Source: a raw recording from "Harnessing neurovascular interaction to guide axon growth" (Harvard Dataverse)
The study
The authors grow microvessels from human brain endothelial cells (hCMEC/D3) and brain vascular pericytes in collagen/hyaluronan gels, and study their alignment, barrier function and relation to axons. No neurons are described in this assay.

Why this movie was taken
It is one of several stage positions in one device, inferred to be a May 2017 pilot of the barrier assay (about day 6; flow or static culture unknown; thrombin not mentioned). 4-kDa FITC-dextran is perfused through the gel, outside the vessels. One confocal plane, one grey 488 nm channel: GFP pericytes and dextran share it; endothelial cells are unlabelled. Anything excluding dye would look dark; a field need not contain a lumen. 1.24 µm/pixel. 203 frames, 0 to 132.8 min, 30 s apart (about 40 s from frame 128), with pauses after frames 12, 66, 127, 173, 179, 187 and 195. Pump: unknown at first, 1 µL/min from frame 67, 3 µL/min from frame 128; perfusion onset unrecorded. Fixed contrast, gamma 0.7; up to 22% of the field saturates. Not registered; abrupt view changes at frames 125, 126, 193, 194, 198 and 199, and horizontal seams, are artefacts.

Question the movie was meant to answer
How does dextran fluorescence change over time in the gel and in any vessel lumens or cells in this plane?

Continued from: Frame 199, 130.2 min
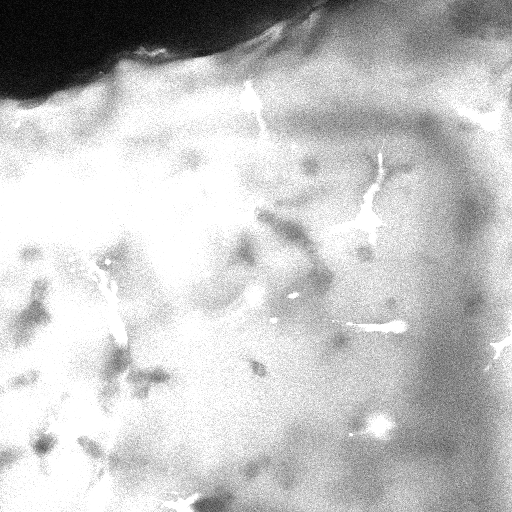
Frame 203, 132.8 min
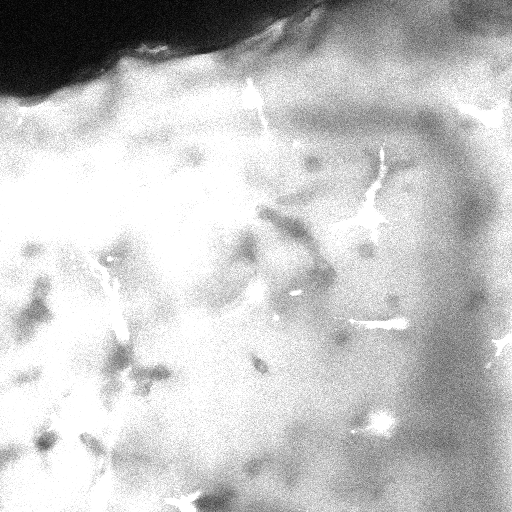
The gel has reached a near-steady dextran level in this plane. Over 2.6 minutes the matrix shows no clear gain, even on the right and in the central gel, where the signal is not fully saturated. The fast loading that began near 117 min on the recording clock has therefore largely stopped, probably because the gel is now close to balance with its new supply. Saturation would hide any further rise on the left.

The square-bent band, about 100 µm wide along its right limb, stays darker than loaded gel on both sides. It has brightened in step with that gel throughout, with no delay, so it behaves like a shadow cast on loaded matrix and not like a structure that excludes tracer.

The cord-like string and left-hand patches remain unfilled, and the black corner is unchanged. The pericytes stay anchored. The spindle-shaped cell looks thinner and the compact central body crisper, while the whole field shifts a few micrometres, so focus explains this better than cell movement.

The recording thus shows late gel loading around dextran-excluding bodies, but without a resolved lumen it does not measure endothelial barrier function.

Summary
Brain pericytes and unlabelled endothelial cells share a collagen/hyaluronan gel, and 4-kDa dextran entering from outside should outline whatever excludes it. Times here follow the recording clock with its pauses, so they differ from the frame labels by up to about 8 min. At first the signal is mainly pericyte GFP. Dextran appears at the right edge from about 13 min, and its early rise sweeps leftward between about 16 and 23 min. The gel then loads at an almost constant rate until about 117 min; neither 1 µL/min (from 40 min) nor 3 µL/min (from 79 min) changes that rate detectably. From about 117 min loading accelerates more than tenfold on the left and sweeps rightward, reaching the right edge by about 122 min. It is nearly steady from about 129 to 132.8 min, though saturation hides the left. Other positions in the same device surge within minutes, so the shared supply changed, not the cells. The upper left corner stays nearly black. Compact dark bodies, probably endothelial cells, emerge as a negative stain and persist. Pericytes remain anchored; most apparent shape changes fit focus drift. Four brief depth changes (69, 118.6, 125.8 and 129.5 min) reveal other pericytes in the gel.

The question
Partly answered. Dextran fluorescence in the gel rises steadily, then more than ten times faster, then levels off: compare 0, 53, 116.6 and 132.8 min. The four frames at other depths should not enter that curve. Dark bodies become greyer, but each keeps a roughly constant fraction of the surrounding brightness while the gel rises several-fold. That fits excluded dextran blurred by out-of-plane light and argues against slow filling. Pericyte interiors cannot be assessed, because GFP and dextran share one channel. No lumen is resolved, so the movie does not measure vessel barrier function. The black corner is not evidence for one, since its frayed border looks more like a gel edge. Saturation also prevents quantification on the left late in the movie.

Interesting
1. Elongated dark bodies form a curved string beginning at the star-shaped pericyte's arm (from about 53 min to the end). It could be an endothelial cord contacted by a pericyte. Confidence is moderate for cells, low for a cord or lumen. Endothelial and nuclear labels, a z-stack and a separately coloured luminal tracer would test this.

2. Bead-like GFP spots surround the long left pericyte's branched tip and keep their arrangement for much of the movie. They could be varicosities on thin processes or fragments left by earlier retraction. Confidence is low for either. A membrane label with high-resolution z-stacks would show continuity; a viability dye would test for damage.

3. Tracer first arrives from the right but surges in from the left, about 38 min after the 3 µL/min setting began. The surge also appears at other positions in the device, so it probably reflects a delayed or newly opened supply path, or an unrecorded change at the pump. Confidence is high for the surge and its direction in this plane, low for its cause. Inlet imaging, pressure recording and tracer beads would test this.

